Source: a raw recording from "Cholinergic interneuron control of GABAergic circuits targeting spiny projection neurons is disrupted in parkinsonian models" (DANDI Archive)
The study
The authors compare striatal circuits in healthy mice and Parkinson's disease models, asking how cholinergic interneurons, through acetylcholine, influence GABAergic interneurons that regulate spiny projection neurons.

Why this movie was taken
It is one of many repeated trials collected to compare electrically evoked acetylcholine release between control and model mice. This is model mouse 2 (male C57BL/6; keywords include dopamine depletion), slice 1, field 6, trial 3, in a live 280 µm sagittal brain slice. GRAB-ACh3.0, a membrane sensor, brightens on binding extracellular acetylcholine. Any drug treatment is listed only in a trials table not supplied here. Left: fluorescence (0 to 1118 raw units). Right: dF/F against the 3 s before the pulse, from -20% (black) to +150% (white), the same scale in every clip. The field is a disc 50 µm across (0.13 µm pixels); corners and central dot are unscanned. The clip has 200 frames, about 0.05 s apart, from 0 to 10.22 s. One electrical pulse is logged at 4.95 s, from a bipolar electrode outside the field. Frames are smoothed over three time points and spatially, so fine detail and exact onset are blurred; flicker is photon noise. Motion and bleaching are uncorrected.

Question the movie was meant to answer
Does sensor fluorescence change around a single electrical pulse in this field, and if so when, where, how much and for how long?

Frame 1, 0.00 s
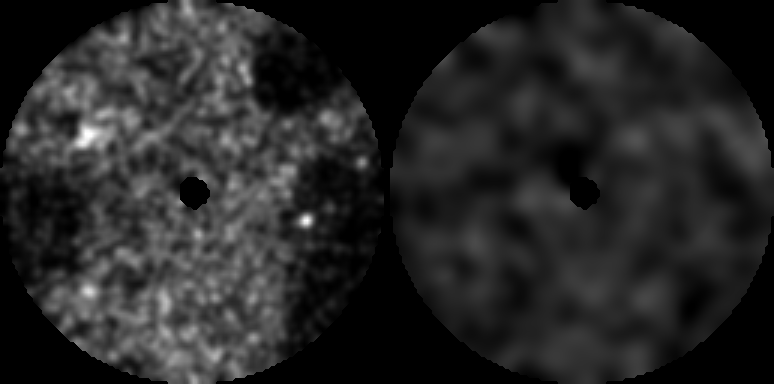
The striatal slice is at rest, about 5 s before the pulse, with acetylcholine near whatever level the later baseline will define. GRAB-ACh3.0 sits in the membranes of a dense felt of fine processes, giving the grainy fluorescence across most of the field. The dim patches at the edges, roughly 10 µm or more across, are probably cell bodies, mostly spiny projection neurons, though vessels or fibre bundles could also exclude sensor. The few bright spots are probably sensor-rich membrane or autofluorescent material, and a single frame cannot show release there.

In striatum generally, acetylcholine comes mainly from sparse cholinergic interneurons, which fire spontaneously and have very dense axons. Acetylcholinesterase clears it quickly, autoreceptors restrain release, and dopamine acting on D2 receptors slows these cells. Dopamine loss, as the keywords suggest for this mouse, could weaken that last brake. The pulse should excite local axons, so sensor brightening would report how much acetylcholine escapes into the extracellular space, and its decay would reflect clearance plus sensor unbinding.

For now dF/F lies near zero with weak, scattered mottling that fits photon noise. That does not mean acetylcholine is absent, because steady tonic release would be hidden within the baseline.

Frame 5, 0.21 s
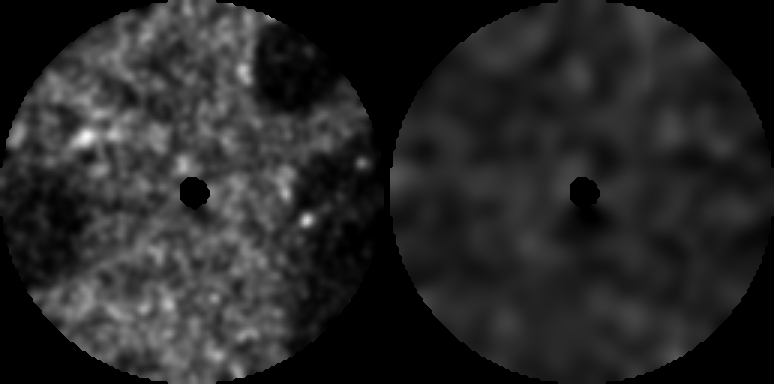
Acetylcholine around these processes shows no detectable change over the first 0.2 s: dF/F stays close to zero across the neuropil, and its faint patches reshuffle from frame to frame without growing, spreading or holding their place, as photon noise would. No release event stands out, though spontaneous firing of cholinergic interneurons, if it continues in this slice, could produce transients too small or too brief to survive the noise and the smoothing.

The dark, probably somatic, patches and the brightest spots keep their positions, so the tissue is steady enough here to compare the same membrane over time. The spots persist without flaring, which fits sensor-rich membrane or autofluorescent material better than brief puffs of transmitter. The short-lived dark patches beside the unscanned centre move from one side of it to another, so they are more likely noise or a scan-edge effect than local loss of acetylcholine.

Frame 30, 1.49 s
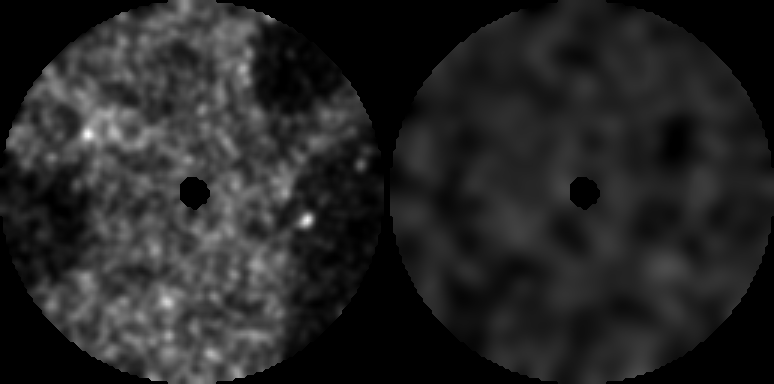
Acetylcholine in the neuropil shows no detectable release event through 1.5 s: each small light or dark dF/F patch is gone or elsewhere about 0.2 s later, including those over sensor-rich neuropil. A real release event would probably behave differently. A sizeable transient, decaying by acetylcholine clearance and sensor unbinding, should linger in the same place across several neighbouring frames.

That argues against a large, synchronous spontaneous release in this field so far. It does not show that the cholinergic interneurons are silent: their unsynchronised firing, with rapid breakdown by acetylcholinesterase, could hold acetylcholine at a nearly steady level that dF/F cannot reveal. Averaged over the neuropil, fluorescence has slipped by about 2-3% since the start. This slow, smooth fall is probably bleaching, though a small drop in tonic acetylcholine would look the same. The dark, probably somatic, areas stay in place, so tissue drift is not involved.

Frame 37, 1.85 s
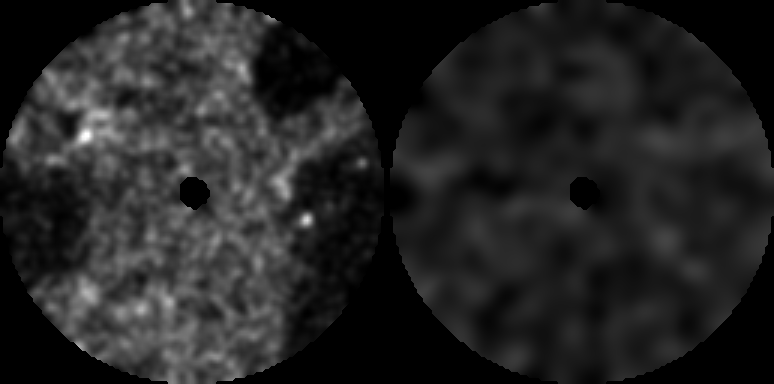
Acetylcholine in the neuropil still shows no detectable release event through 1.85 s. The faint light patches last only a frame or two, which the three-point smoothing alone can produce, and none grows or spreads as a release event would.

The dF/F baseline window only begins at about 1.95 s, and the averaged neuropil still sits about 1-2% above that reference, down from roughly 4-5% at the start. A decline this slow and even fits bleaching, so tonic acetylcholine has probably changed little. A gradual shift in the tonic level could nevertheless be hidden within the same slope.

The rounded dim area near the upper edge, about 12 µm across, fits a spiny projection neuron's cell body. The elongated one beside the isolated bright spot is about 30 µm long and 10 µm wide. That is long for one such soma, so a fibre bundle, a vessel or adjoining cells is more likely there.

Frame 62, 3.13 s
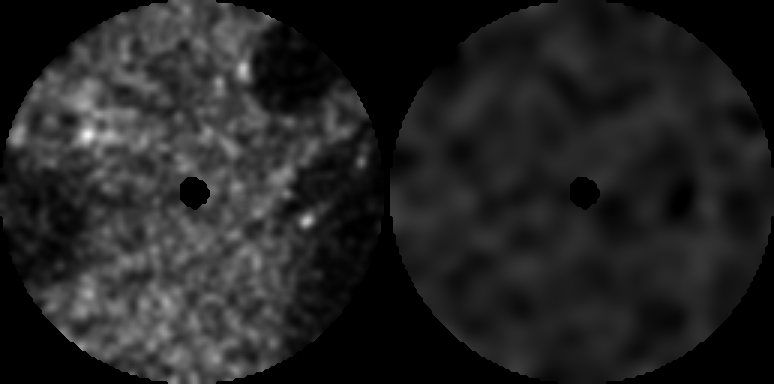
Acetylcholine in the neuropil still shows no detectable release event through 3.13 s, about 1.8 s before the pulse. These frames now fall almost entirely inside the baseline window, so dF/F should average near zero. A sizeable transient would still stand out against that average, and none does.

The most noticeable dips, at 2.26 and 3.13 s, fall on and just beside the isolated bright spot, at the border of the sensor-poor area. They do not overlap exactly, so local loss of acetylcholine is unlikely. Few photons and a small baseline make dF/F noisy there. The outer end of the neuropil strip between the rounded, probably somatic, area and the right sensor-poor area rises to about 25% near 2.4 s and again near 2.7 s. Brief excursions of this size therefore occur there without any stimulus.

The sensor-poor areas hold their place, while the averaged neuropil keeps slipping by about 1% per second, probably through bleaching. If cholinergic interneurons are firing tonically, release and breakdown by acetylcholinesterase are probably near balance beneath that slope.

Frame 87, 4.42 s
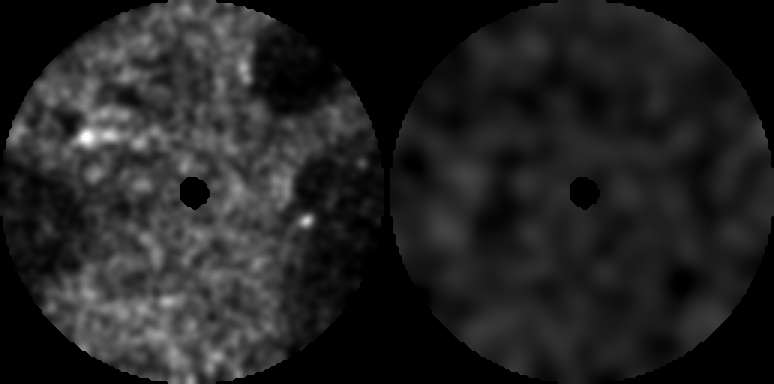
Acetylcholine in the neuropil still shows no detectable release event through 4.42 s, about half a second before the pulse. The light and dark patches in dF/F change place between frames about 0.2 s apart, and none grows, spreads or outlasts its neighbours as a sizeable sensor transient should. The sensor-rich membrane beside the brightest left-hand spot looks like a short streak at 4.42 s, but dF/F shows no matching rise there. Photon noise on dense membrane is therefore likelier than local release.

Several of the deeper dips again fall in or beside sensor-poor areas, at changing positions. This supports the earlier reading that a small baseline makes dF/F noisy there, rather than acetylcholine being lost.

The neuropil is now about 5% dimmer than at the start, and the slow loss fits bleaching; the sensor-poor areas have not moved. Tonic release and breakdown by acetylcholinesterase are probably still near balance. Because the background slopes gently downward, a broad rise after the pulse could not be blamed on it.

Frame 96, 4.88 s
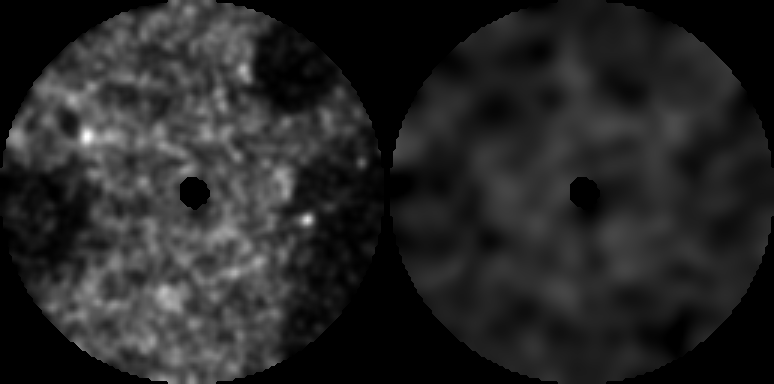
Acetylcholine in the neuropil shows no clear change up to 4.83 s, but in the frame at 4.88 s, the last labelled well before the pulse, sensor signal lifts slightly in the middle of the field. GRAB-ACh3.0 dF/F averages about 10% within roughly 14 µm of the centre, against about 1% frame-to-frame scatter, while the neuropil farther out stays at zero. The lift is too weak to show patch by patch, but it is not flicker.

It need not mean that cholinergic axons released transmitter before the pulse. The three-point smoothing mixes in a quarter of the next frame, at about 4.93 s, whose scan probably spans the pulse at 4.95 s, so the first evoked release can leak backward in time. A central lift would follow if the beam reached the middle of the disc last, after the pulse. A spontaneous central release is the alternative.

The streak of sensor-rich membrane seen at 4.42 s has faded back to mainly its bright spot, supporting the noise reading. The sensor-poor areas hold their place, so tissue movement is an unlikely cause of the lift.

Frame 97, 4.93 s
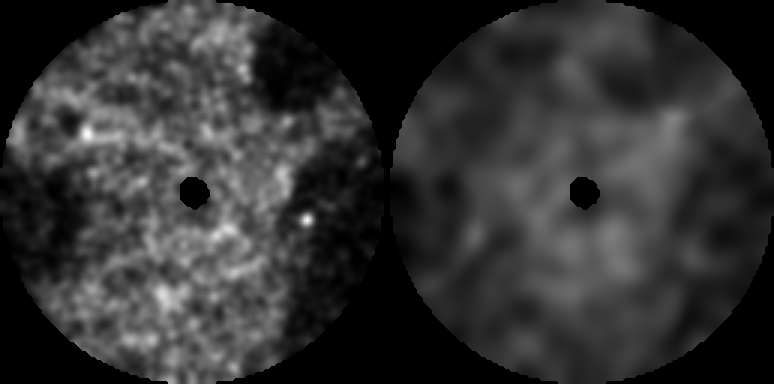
Extracellular acetylcholine is now rising in the neuropil, strongly in the middle of the field and only weakly toward its rim. GRAB-ACh3.0 dF/F climbs within one frame from about 10% to an average of 34% inside roughly 14 µm of the centre, reaching 40-50% in places, but only to about 14% farther out. The raw signal from the same processes brightens. The sensor-poor areas hold their place, so tissue movement is an unlikely cause. The faint lift at 4.88 s was probably the leading edge of this rise.

The label falls just before the 4.95 s pulse, but the scan probably spans it and smoothing mixes in the next frame, so this fits evoked release without showing that it began early. The pulse probably excites many cholinergic axons together, from release sites dense enough to raise the signal over tens of micrometres.

The centre's lead should not be read as a wave or as diffusion outward. Other fields in this data set, from different slices and animals, also lead at the centre, which fits a scan that reaches the middle of the disc last. The smaller uneven patches could reflect local release, sensor density or photon noise.

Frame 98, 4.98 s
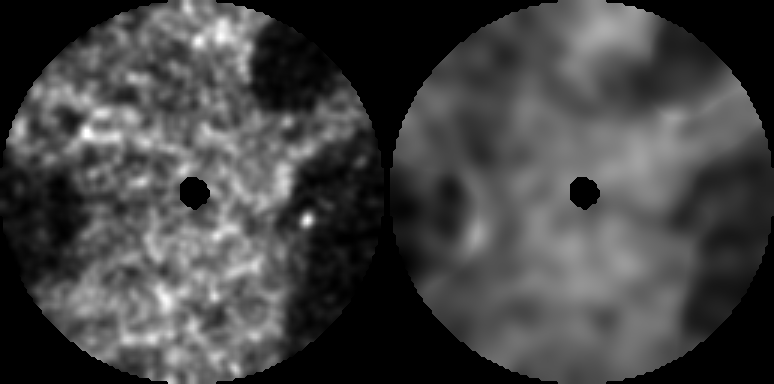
Acetylcholine is now rising across nearly all the sensor-bearing neuropil. GRAB-ACh3.0 dF/F reaches about 50-75% through the centre, with patches near 80-90%, and the rise now includes the neuropil nearer the rim, averaging about 40%, which lagged one frame ago. This growth confirms the response suspected at 4.93 s and fits one pulse making many cholinergic axons release together. Smoothing spreads a step over about three frames, and the scan probably sampled the rim before the pulse and the centre after it. The late filling of the edges therefore gives no evidence of diffusion outward.

Some patches keep their place, including one bordering the left sensor-poor area, but neighbouring frames share data, so they are not yet proven release hotspots. The sensor-poor areas rise much less in dF/F, partly because they hold little sensor and partly because dim regions are damped in this display, so they say little about acetylcholine there. The isolated bright spot shows no matching dF/F peak, which makes autofluorescence more likely than responsive sensor. The signal has not visibly peaked, so neither clearance nor autoreceptor restraint can be judged yet.

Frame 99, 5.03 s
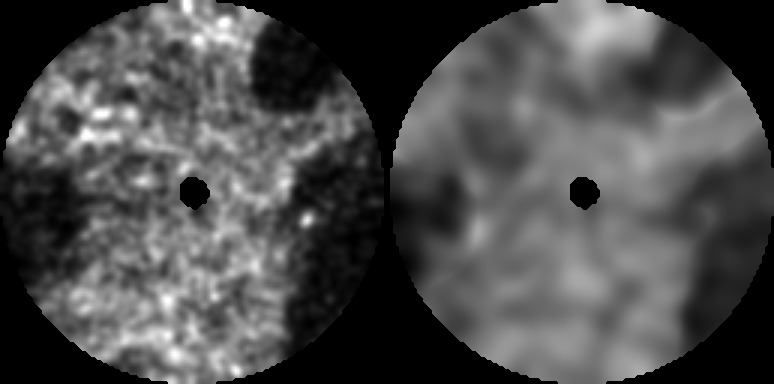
Acetylcholine is still bound to sensor across the neuropil, but the rise is levelling off. GRAB-ACh3.0 dF/F in the centre stays near 60-75%, little changed from 4.98 s, while the outer neuropil catches up: its average climbs from about 40% to 57%, and a patch at the upper edge reaches about 100-110%. This is the first labelled frame whose smoothing should include only scans after the pulse, so the levelling probably means that release has largely finished and sensor binding is near its peak. One frame cannot show a true plateau.

The lag surrounds the centre on all sides, as scan timing would produce, so outward diffusion is not established. The upper-left neuropil beside the brightest left-hand spot still holds a patch near 30%. It lies on some of the brightest resting membrane, so fluorescence that does not respond to acetylcholine probably lowers its dF/F, although its absolute rise is also smaller than in the centre; sparser release is possible too. The bright patch bordering the left sensor-poor area persists, modestly favouring a local difference over noise, although these frames share scans. No broad decay is visible yet.

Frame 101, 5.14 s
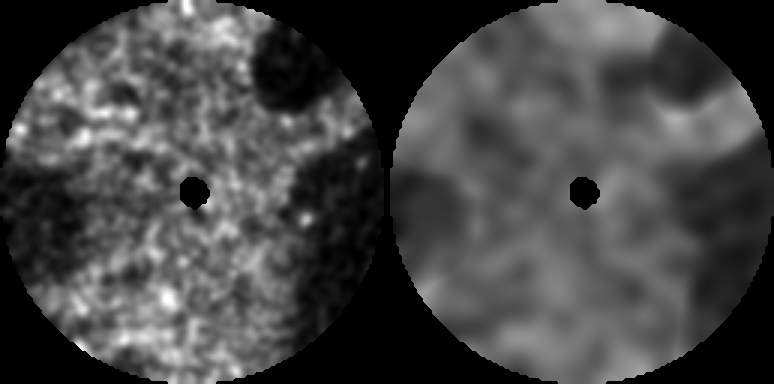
Acetylcholine bound to the sensor is now falling across much of the neuropil, so clearance has probably overtaken any remaining release within 0.2 s of the pulse. GRAB-ACh3.0 dF/F in the central and lower neuropil slips through 5.08 s, from about 60-75% to roughly 40-55%, while the sensor-poor areas hold their place. The outer neuropil follows slightly later, as it did on the way up, which fits scan timing. A decline this broad and stepwise is unlikely to be flicker, and is far faster than the bleaching of about 1% per second before the pulse. Breakdown by acetylcholinesterase probably drives it, but sensor unbinding also shapes the decay, so free acetylcholine may have fallen sooner.

The decline is uneven. The neuropil strip between the rounded, probably somatic, area and the right sensor-poor area still averages about 70%, locally more, which is its own peak rather than a fall. The patch bordering the left sensor-poor area has dropped from about 80% to the level of its surroundings. The dim upper-left patch persists near 22%, which favours a local difference in release or sensor response over noise.

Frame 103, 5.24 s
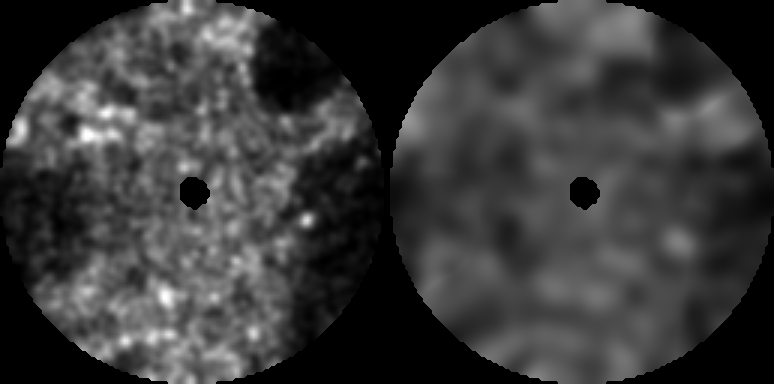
Acetylcholine bound to the sensor keeps falling across nearly all the neuropil, so clearance now clearly outpaces any continuing release. GRAB-ACh3.0 dF/F in the centre drops through 5.19 s from about 40-55% to roughly 25-40%, and the same processes dim in the raw signal. About half of the peak rise is therefore gone within 0.3 s of the pulse, which probably reflects fast acetylcholinesterase breakdown seen through slower sensor unbinding. No second rise suggests a further synchronous release.

The strip between the rounded, probably somatic, area and the right sensor-poor area has also declined, to about 45-65%. It still exceeds the centre, as does part of the upper edge, which could mean more local release, slower clearance or noisy baselines. A small patch near 60% appears about 4 µm from the isolated bright spot, at the sensor-poor border. Its two frames share scans and the baseline there is small, so late local release is not established.

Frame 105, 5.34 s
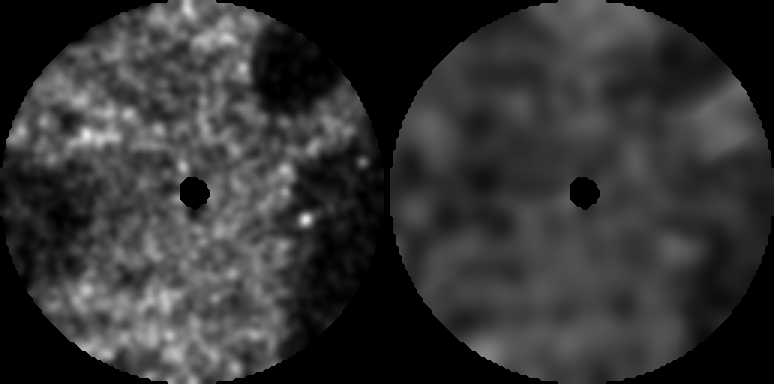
Acetylcholine bound to the sensor keeps declining, though more gradually than just after the peak. GRAB-ACh3.0 dF/F in the centre slips through 5.29 s from about 25-40% to roughly 15-30%, so around two fifths of the peak rise remains 0.4 s after the pulse. Smaller steps at lower signal fit a roughly exponential decay, as expected when acetylcholinesterase clears transmitter and sensor unbinding also slows the fall; the two are not separable here.

The neuropil left of the centre is nearest baseline, at about 10-20%, while the lower neuropil stays near 25-30%. The sensor-rich membrane at the upper left also dims in the raw signal.

The strip between the rounded, probably somatic, area and the right sensor-poor area remains among the highest, averaging just under 40%. Its excess now spans scans not shared by smoothing, so noise alone is less likely; more release, slower clearance or more responsive membrane could explain it. The small patch near the isolated bright spot fades, giving no sign of separate late release.

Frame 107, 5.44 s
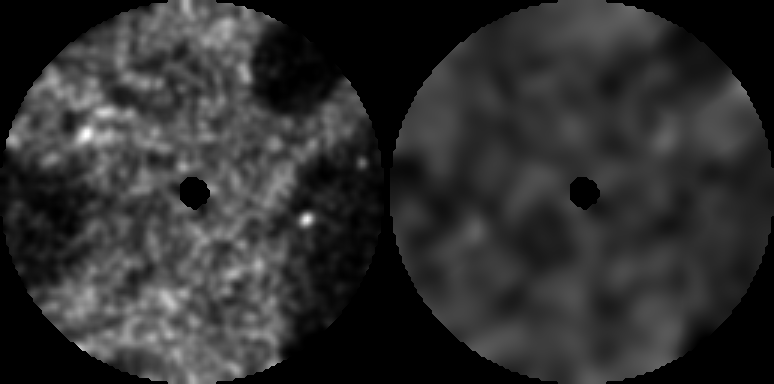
Acetylcholine bound to the sensor is still declining, but now slowly enough that photon noise locally matches the change per frame. GRAB-ACh3.0 dF/F in the central and lower neuropil eases from about 15-30% to roughly 10-20%, with a patch below and left of the centre close to baseline by 5.44 s. About 0.5 s after the pulse, roughly a quarter of the peak rise remains in the centre and three tenths over the whole neuropil. Acetylcholinesterase has probably removed most of the released transmitter, leaving a tail set partly by sensor unbinding; continuing weak release cannot be excluded.

The strip between the rounded, probably somatic, area and the right sensor-poor area falls to about 30%, similar to the upper edge. Its peak was only modestly above the centre's, yet it reached half of that peak near 5.39 s, about 0.1 s after most of the neuropil. Later or longer release, or slower local clearance, explains that better than simply a larger response. The upper edge, by contrast, rose higher but halved on time. A small patch bordering the left sensor-poor area stands out again at about 33%, twice the average of the neuropil. The small patch near the isolated bright spot is gone by 5.39 s, which favours noise over local release.

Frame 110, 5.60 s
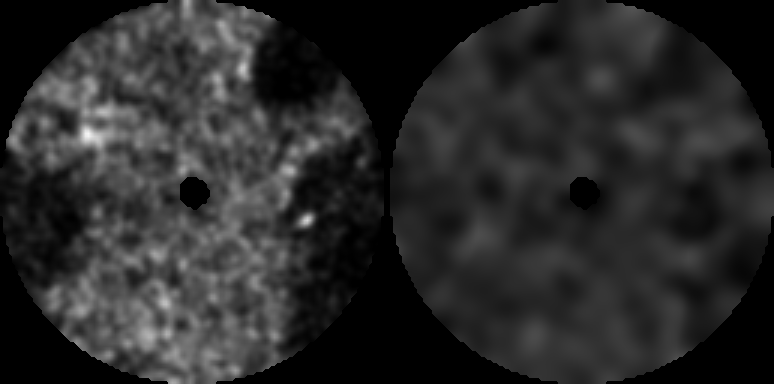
Acetylcholine bound to the sensor is approaching its pre-pulse level, about 0.65 s after the pulse. GRAB-ACh3.0 dF/F in the central and lower neuropil eases from about 10-20% to roughly 5-12%, so perhaps a tenth to a sixth of the peak rise remains. The change per frame is now smaller than the local flicker, but the dimming is broad and continues the earlier trend. Acetylcholinesterase clearance and slow sensor unbinding could both produce this tail, and no rebound suggests another synchronous release.

The strip between the rounded, probably somatic, area and the right sensor-poor area falls to about 15-20%, losing most of its excess. The small patch bordering the left sensor-poor area falls much less, from about 33% to 27%, and so now stands well above the average neuropil. It lies where an early peak appeared at 4.98 s, so slower local clearance or weak continued release is possible, although its small baseline makes it noisy. The deep dip at 5.55 s lies just beside the isolated bright spot, where similar dips occurred before the pulse; noise or a slight shift is likelier there than acetylcholine falling below baseline.

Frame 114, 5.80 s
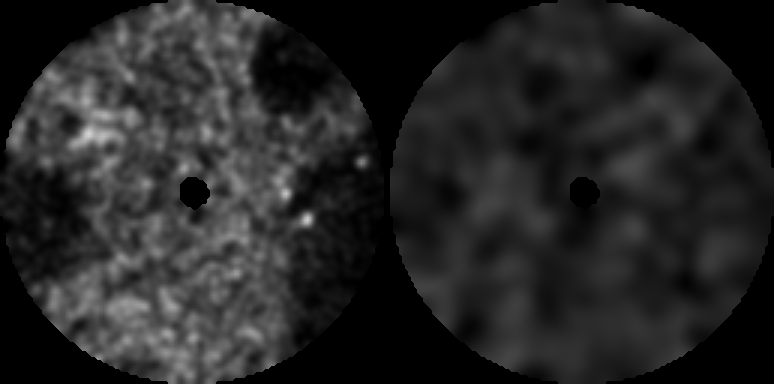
Acetylcholine bound to the sensor is now almost back to its pre-pulse level, about 0.85 s after the pulse. GRAB-ACh3.0 dF/F across most of the neuropil eases from about 5-12% to roughly 0-8%, so probably less than a tenth of the peak rise remains, and most of the shifting patches now match the resting flicker. With no second rise or broad undershoot, the response looks like one release episode followed by clearance, although small changes in tonic release would be hidden.

The small patch bordering the left sensor-poor area is the last clear exception. It is still near 30% at 5.65-5.70 s, then drops to resting level by 5.80 s, so a briefly prolonged local signal is more likely than a lasting change. The strip between the rounded, probably somatic, area and the right sensor-poor area keeps only a weak patch near 10-20% at its inner end, which barely exceeds noise.

Two small points sharpen in the raw signal along the right sensor-poor border from 5.70 s without a matching dF/F rise. Photon noise or a slight focus shift across sensor-rich membrane is therefore likelier than local release.

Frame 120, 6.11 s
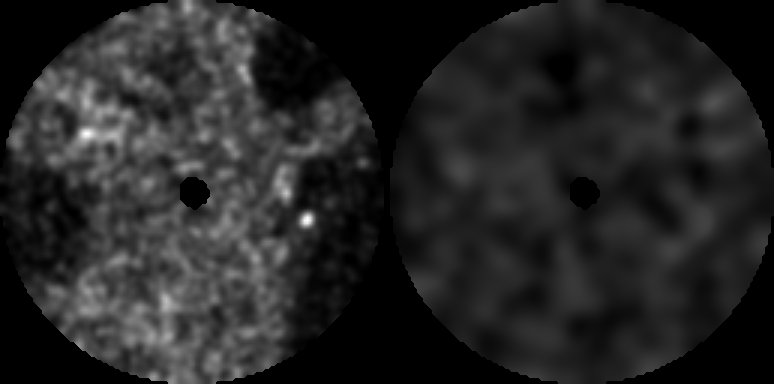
Extracellular acetylcholine has nearly returned to its pre-pulse level by 6.11 s, about 1.15 s after the pulse. GRAB-ACh3.0 dF/F now lies around 0-5% over most of the neuropil, with patches that shift as they did at rest. Averaged over the neuropil, and allowing for the slow bleaching, a residue of about 3% dF/F remains, roughly a twentieth of the peak. It could be the last bound sensor or a little lingering transmitter, and it depends on extending the bleaching trend correctly.

At the outer end of the strip between the rounded, probably somatic, area and the right sensor-poor area, a patch near 25-30% appears at 5.96 s, then weakens and splits by 6.11 s. Excursions of similar size occurred at this place before the pulse, near 2.4 and 2.7 s, and it lies at the noisy rim of the field. Photon noise or a slight focus shift of sensor-rich membrane is therefore likelier than local release. The neuropil elsewhere does not join in, which argues against another synchronous release.

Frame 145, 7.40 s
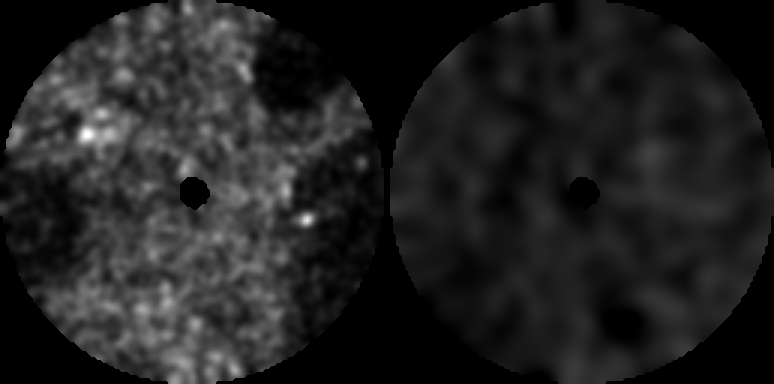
Acetylcholine in the neuropil settles at its pre-pulse level between 6.11 and 7.40 s, about 2.45 s after the pulse. GRAB-ACh3.0 dF/F averages about 2% at 6.11 s and about -1% from 7 s, with faint patches that change place as they did at rest. The last small residue of the response fades by about 6.5 s, after which the average follows the slow bleaching seen before the pulse. There is no second synchronous release. The patch at the outer end of the strip is gone by 6.32 s, leaving no sign of continued local release there.

In other work, cholinergic interneurons often pause after synchronous excitation, through intrinsic potassium currents reinforced by dopamine acting on D2 receptors, and the pause is absent after chronic nigrostriatal lesions (PMC12187130). No undershoot beyond the bleaching trend appears here, but a pause that only slightly lowered tonic acetylcholine could be hidden. The deep dip in the lower neuropil at 7.40 s is local and absent at 7.19 s, so noise is likelier than acetylcholine loss. The sensor-poor areas hold their place, so drift is unlikely to be masking a large remaining signal.

